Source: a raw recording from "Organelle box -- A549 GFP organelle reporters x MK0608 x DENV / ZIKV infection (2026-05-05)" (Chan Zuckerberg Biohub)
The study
Live A549 human lung adenocarcinoma cells carrying one GFP organelle marker and one mCherry virus reporter are imaged with or without dengue or Zika virus, and with the viral replication inhibitor MK-0608 or its solvent DMSO.

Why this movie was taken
It is one of 16 fields of the Zika virus plus DMSO well, collected as part of an organelle-by-infection set; it was not chosen for its content. Uninfected DMSO and uninfected MK-0608 wells were filmed with the same marker. Top left: GFP-TOMM20 (mitochondrial outer membrane), maximum projection that may miss part of the cell depth. Top right: label-free phase, one plane. Bottom left: mCherry pAL17, a ZIKV translocation sensor; from general knowledge, not the record, such sensors are anchored in the endoplasmic reticulum and enter the nucleus once cut by viral protease. Bottom right: merge, GFP green, mCherry magenta. Spinning-disk confocal, 0.353 µm per pixel, gamma 0.7, fixed contrast; bright parts can saturate. Four frames, at 0, 6, 12 and 18 h after the first; filming began a few hours after virus addition, dose not given. Cells can move, divide or detach unseen between frames. No bleaching, drift or focus correction.

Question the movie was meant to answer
Do sensor location, mitochondria and cell shape change over 18 h in the virus-treated well, and in which cells?

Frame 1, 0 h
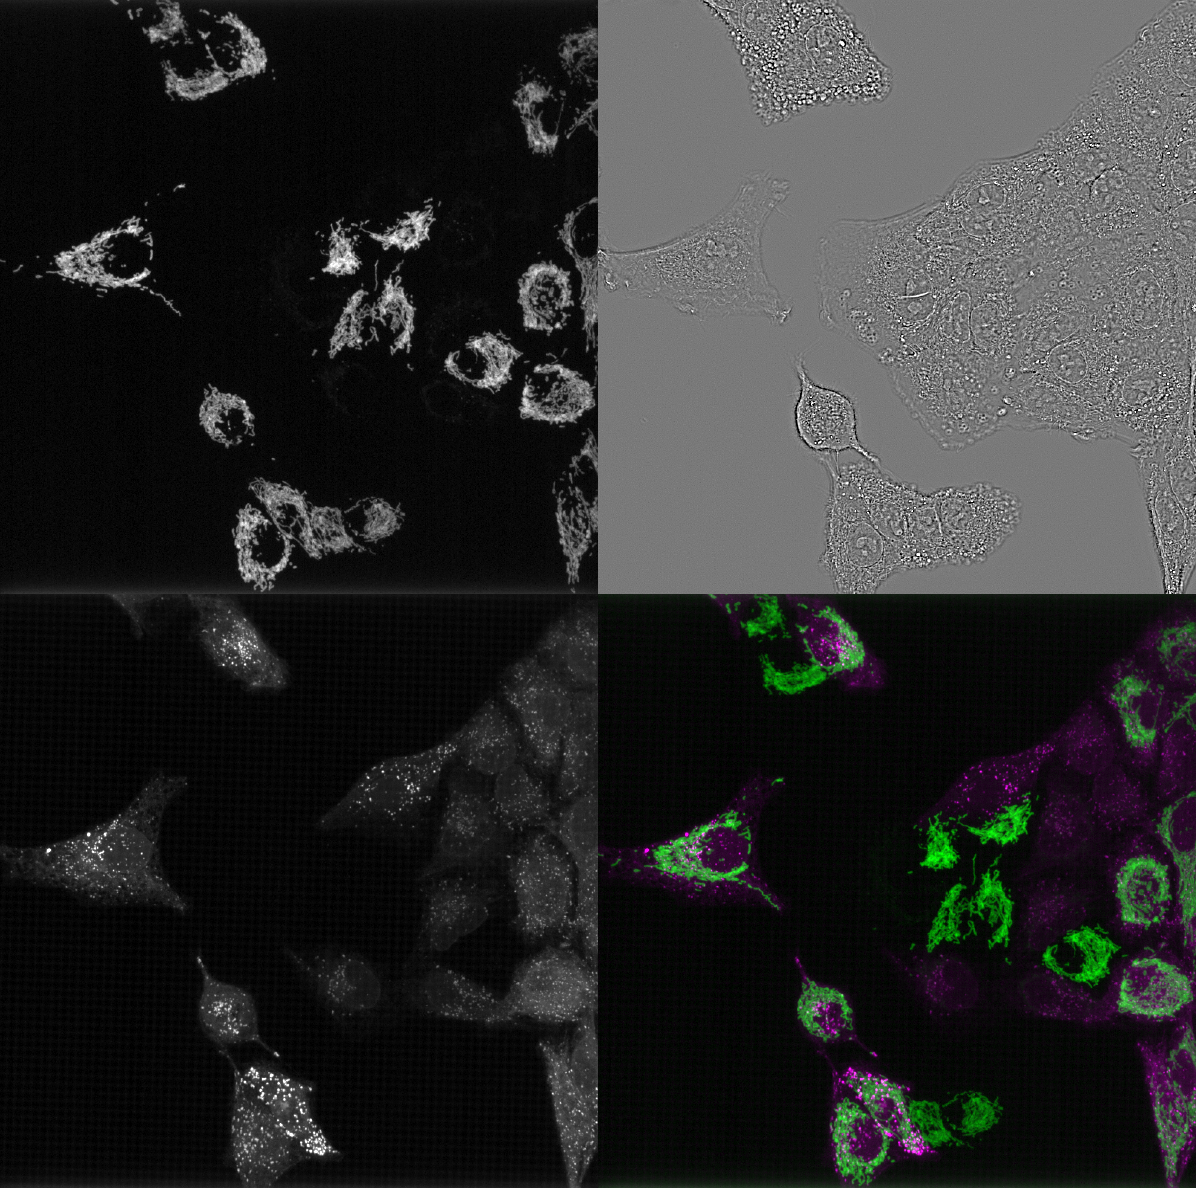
These A549 lung carcinoma cells are a mosaic: some carry GFP-TOMM20, some the Zika sensor, some both, so each cell can answer only part of the question. In general, Zika virus enters through endosomes and translates its genome at the ER as one polyprotein, which NS2B-NS3 protease helps cut while the ER is remodelled into replication sites. The same protease should free the ER-anchored sensor to enter the nucleus, so nuclear mCherry would report viral protein activity, not merely virus contact. DMSO leaves replication uninhibited.

A few hours after virus addition, most cells look intact. They form a flat, cohesive island with spread free edges, beside smaller groups and a triangular single cell. TOMM20 outlines dense, mostly filamentous mitochondria around dark nuclei, reaching into that cell's extensions. The sensor is diffuse with bright puncta, and no nucleus stands out convincingly above its cytoplasm, as expected if little has been cut yet. The puncta may be sensor held in lysosomes or aggregates; they are not evidence of infection. One compact cell with thin processes, and granule-rich cells in the small groups, could reflect stress, division or ordinary variation. Which cells are infected cannot yet be told.

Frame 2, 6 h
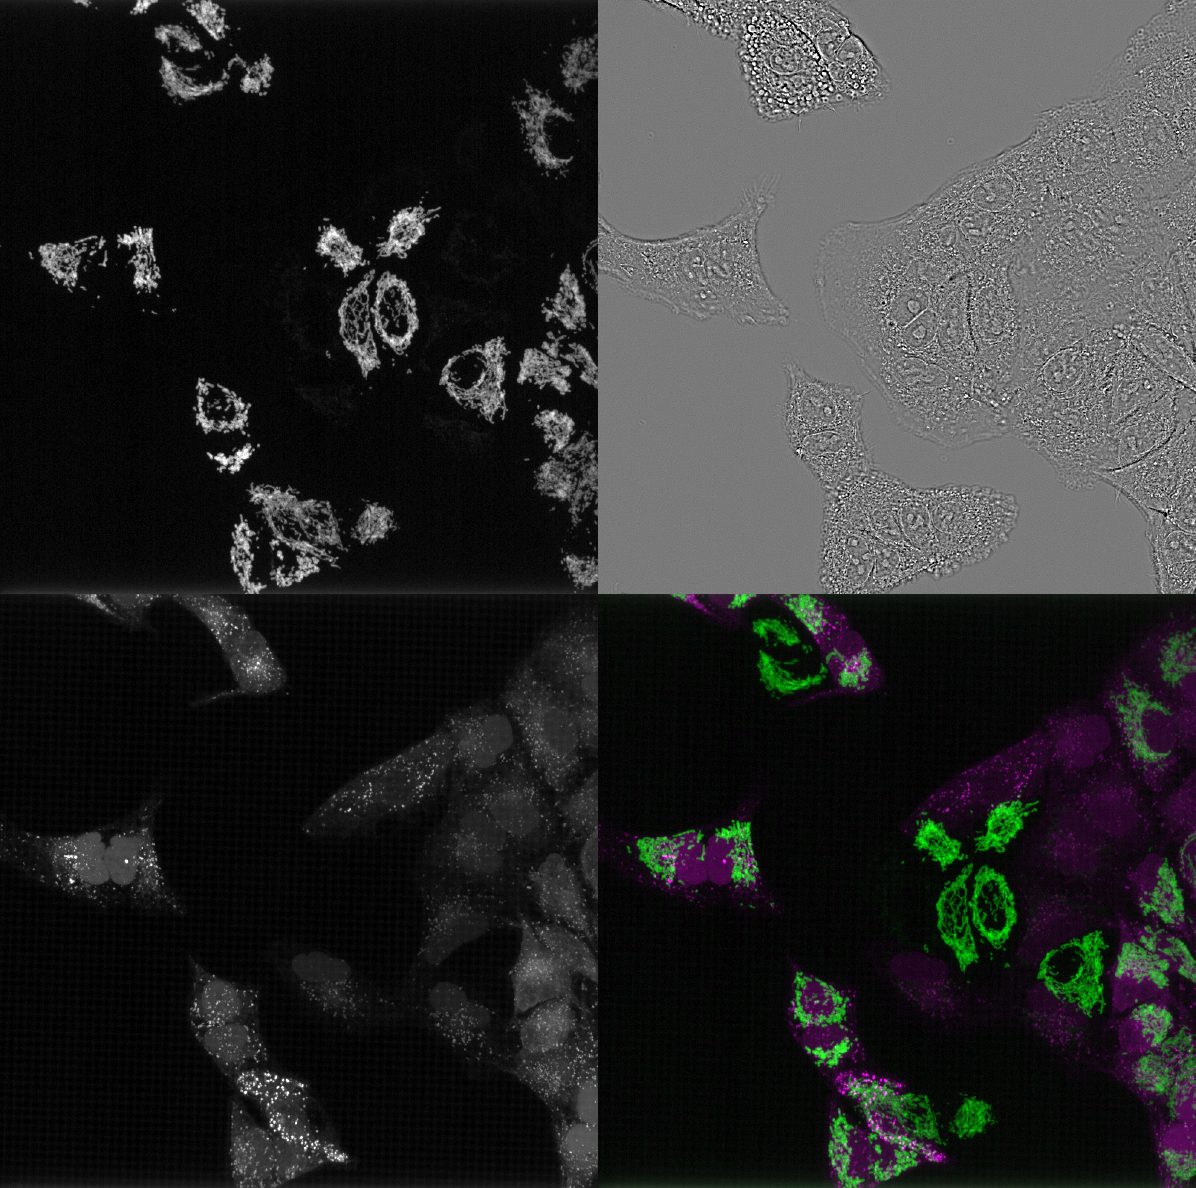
Some sensor-bearing cells now probably contain active Zika protease: their mCherry fills the nuclei smoothly and more brightly than the surrounding cytoplasm. This is clearest in the former triangular single cell and the newly spread pair below it, where nuclei are roughly four to five times the nearby cytoplasm, and weaker in several island cells, including those at the lower edge. It fits viral polyprotein being made and cut over these hours. In the uninfected fields examined, with DMSO or MK-0608, nuclei stay level with or darker than cytoplasm, so reporter leakage alone is an unlikely cause. The most punctate cell in the lower group has no clear nuclear gain, so puncta and translocation are separate features.

Cell division continues in the small groups. The triangular cell now holds two adjacent, notched nuclei with mitochondria on opposite sides; the compact cell has become a spread pair, so its earlier shape was probably pre-mitotic rather than dying; and the cell at the base of the lower group and the sensor-bearing upper cell also show two nuclei each. Because nuclear envelopes open in mitosis, division might help sensor enter these nuclei, but island nuclei brighten without an obvious division. Mitochondria are shorter and clumped in the new pair, possibly after mitotic fission, yet remain filamentous in sensor-dim island cells whose infection status is unreadable. The island stays cohesive, without obvious cell death.

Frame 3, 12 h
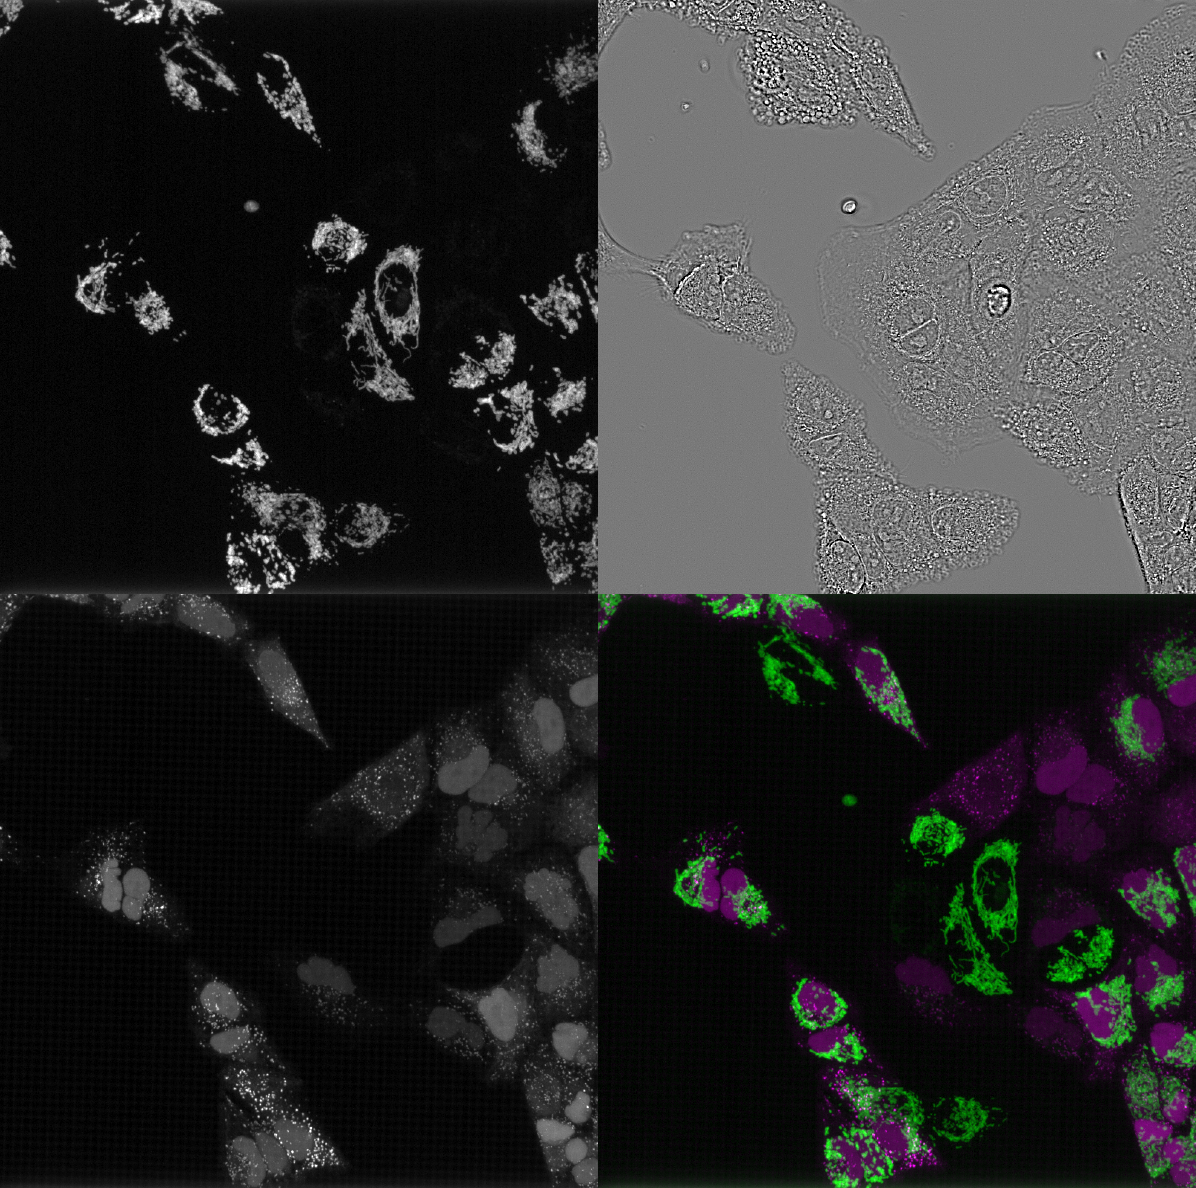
More sensor-bearing cells now appear to contain active Zika protease: mCherry stands out above the cytoplasm in many nuclei along the island and in the smaller groups, and nuclei already positive at 6 h are mostly brighter. Continued nuclear gain fits ongoing sensor cutting as viral protein accumulates. It is not uniform. The heavily punctate cell in the lower group has now joined the positive cells, whereas a punctate cell at the island's upper-left edge still lacks clear nuclear enrichment, so it may be uninfected or at an earlier stage. Many sensor-filled nuclei are bent, notched or petal-shaped. Notched nuclei also occur in uninfected wells, so lobing alone does not mark infection.

Mitochondria do not follow one course. They are short and separate in the sensor-positive pair at the base of the lower group, while a sensor-dim island pair keeps long filaments. An island cell without visible sensor now has two nuclei and two compact mitochondrial clumps in place of one perinuclear network, so it has probably divided; its clumping need not be infection or damage.

Most cells stay attached, but one of two TOMM20-bright, sensor-dim island neighbours has disappeared. A refractile body now overlies the filamentous cell beside its former place, and a smaller TOMM20-positive one floats outside the island. Either could be its remnant, so it probably died, though the death was not seen. Coarse vacuoles in the granular upper cell suggest stress.

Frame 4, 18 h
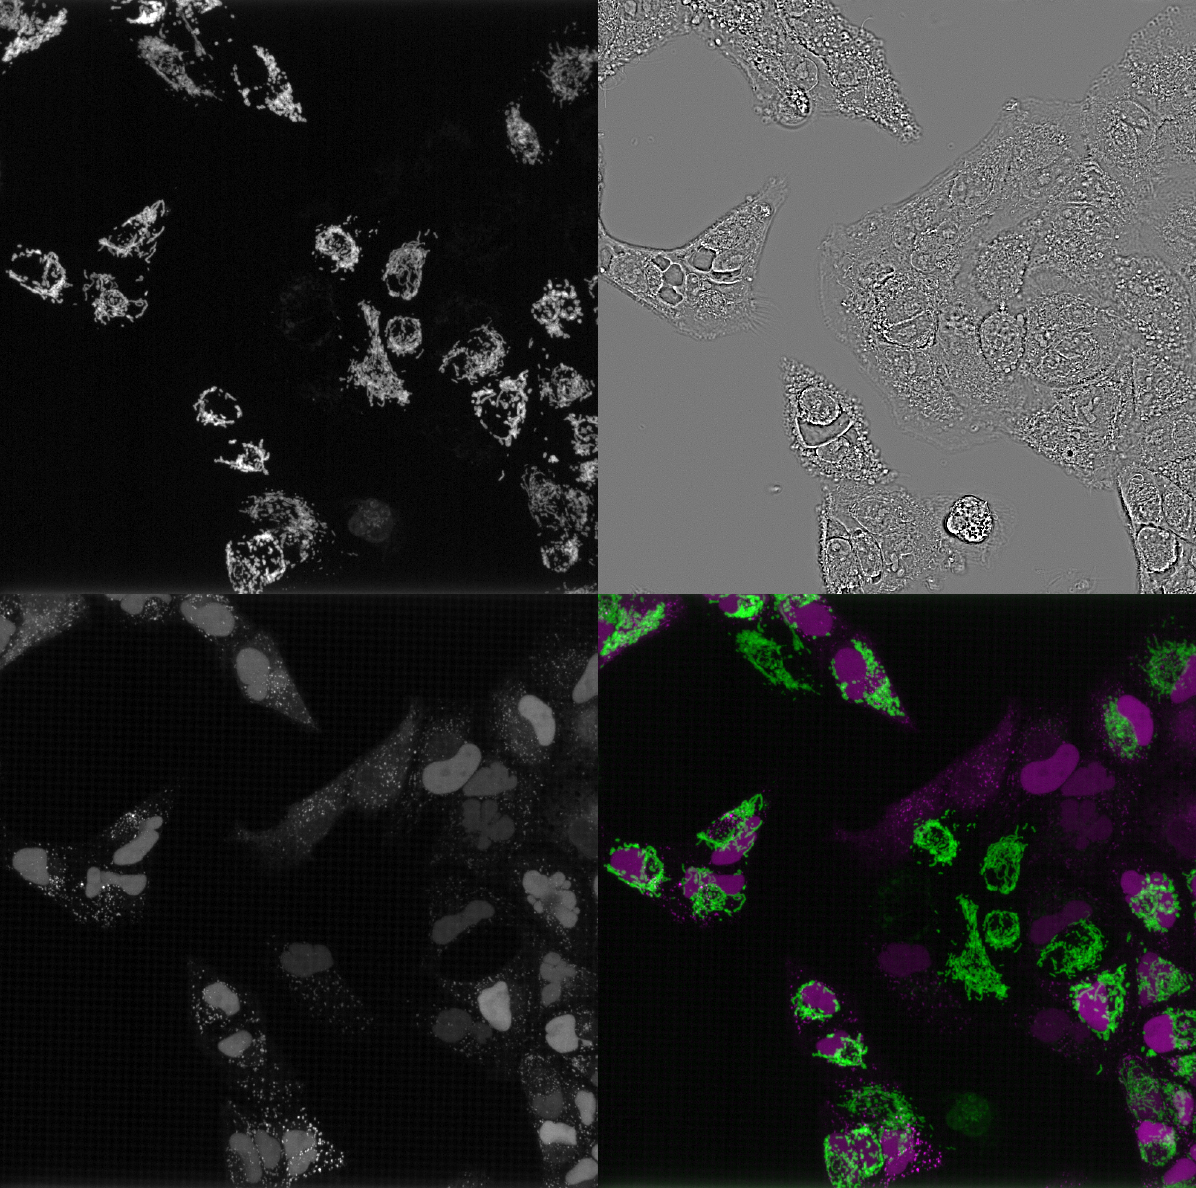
Sensor cutting probably persists: mCherry remains concentrated in nuclei already positive at 12 h, and stands out more sharply from the cytoplasm in several island cells. Some nuclei are more sharply bent or lobed than before. In one island cell, a round region packed with mitochondria sits in the nucleus's concave side. In other Zika-infected cells the ER gathers into a large compartment beside the nucleus (PMC13517270); such a mass may be pressing here, although the ER is unlabelled.

Smooth, clear compartments have appeared beside the nuclei or between cells in the left group, the lower pair and the cells at the island's lower corner, and neither marker fills them. Similar compartments appear by 18 h in the two other infected fields examined but not in three uninfected fields, so they are probably linked to infection. Large vacuoles are likely, since ER-derived vacuoles are known in other Zika-infected cells (PMC9555206), but gaps between neighbours remain possible.

Division continues. The punctate cell at the island's edge is probably now two smaller cells, neither clearly nuclear-positive, and an upper filamentous neighbour has become two small cells with separate mitochondrial rings. The probable sensor-negative daughters seen at 12 h now lie close together with a more filamentous network, as expected after mitosis.

In the lower group, one sensor-negative cell has rounded and blebbed, and its TOMM20 network has become dim and diffuse, suggesting death. Its infection status is unreadable. Most translocated cells remain attached with distinct mitochondria, so probable protease activity has not brought general collapse by 18 h.

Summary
The sensor is a protease readout in living cells: Zika NS2B-NS3, made from the viral polyprotein at the ER, should cut its anchor and let mCherry enter the nucleus. At 0 h, the mosaic A549 cells held diffuse and punctate sensor without convincing nuclear enrichment. By 6 h, mCherry filled several nuclei, including both in the formerly single triangular cell and both in the pair made from the compact cell, so proliferation probably continued early. By 12 h, nuclear sensor was widespread and mostly brighter. At 18 h, it remained concentrated, cytoplasm was comparatively dim in several cells, and many nuclei were bent or lobed, while a punctate edge cell, probably now divided in two, still lacked clear enrichment. Three uninfected fields showed no such nuclear filling over 18 h. This staggered course fits viral protein accumulating at different times in different cells. TOMM20 networks varied: some became short, some stayed filamentous, and some clumping accompanied probable division. Clear compartments appeared by 18 h. Most cells stayed attached, but one sensor-dim cell vanished by 12 h and one sensor-negative cell rounded and lost TOMM20 signal by 18 h.

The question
Largely for the sensor, partly for the rest. Sensor location clearly changes: many sensor-bearing cells in the island and small groups gain nuclear mCherry at 6 h, more at 12 h, and retain it at 18 h; the edge cell and its probable daughters do not clearly do so. Because nuclei in uninfected DMSO and MK-0608 fields do not fill, this change is best explained by infection, though each condition is one well. Mitochondria change in individual cells, but not consistently with translocation: short, separate mitochondria accompany nuclear sensor in the lower group at 12 h, while the sensor-negative cell that clumped had probably divided. Shape changes include divisions, nuclear bending, clear compartments and probable deaths. Sensor-negative cells have unknown infection status, so their changes cannot be assigned to virus.

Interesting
1. Several sensor-filled nuclei are notched by 6 h and become more bent or multilobed at 12–18 h. Perinuclear replication sites may press on the envelope, though abnormal mitosis is possible, and some uninfected nuclei are notched too. The shape change is clear, its cause uncertain. Imaging ER, lamin and viral double-stranded RNA, with an infected MK-0608 comparison, would test this.

2. Smooth, clear compartments appear in or between sensor-positive cells by 18 h. Similar ones appear in two other fields of the infected well but not in three uninfected fields, so a link to infection is moderately supported. They could be large vacuoles, as reported in other Zika-infected cells (PMC9555206), or gaps between retracting neighbours. Membrane and ER labels with z-stacks and a fluid-phase dye would distinguish these.

3. In the heavily punctate lower group, puncta dim between 6 and 18 h as nuclear signal rises, but they are not clearly lost: 148 were detected at 6 h and 135 at 18 h. Puncta might supply cleavable sensor. However, bright puncta also became scarcer in uninfected fields, so turnover, bleaching or focus may explain part of it. Confidence is low. Tracking at shorter intervals with a lysosome marker and a cleavage-resistant sensor would test this.

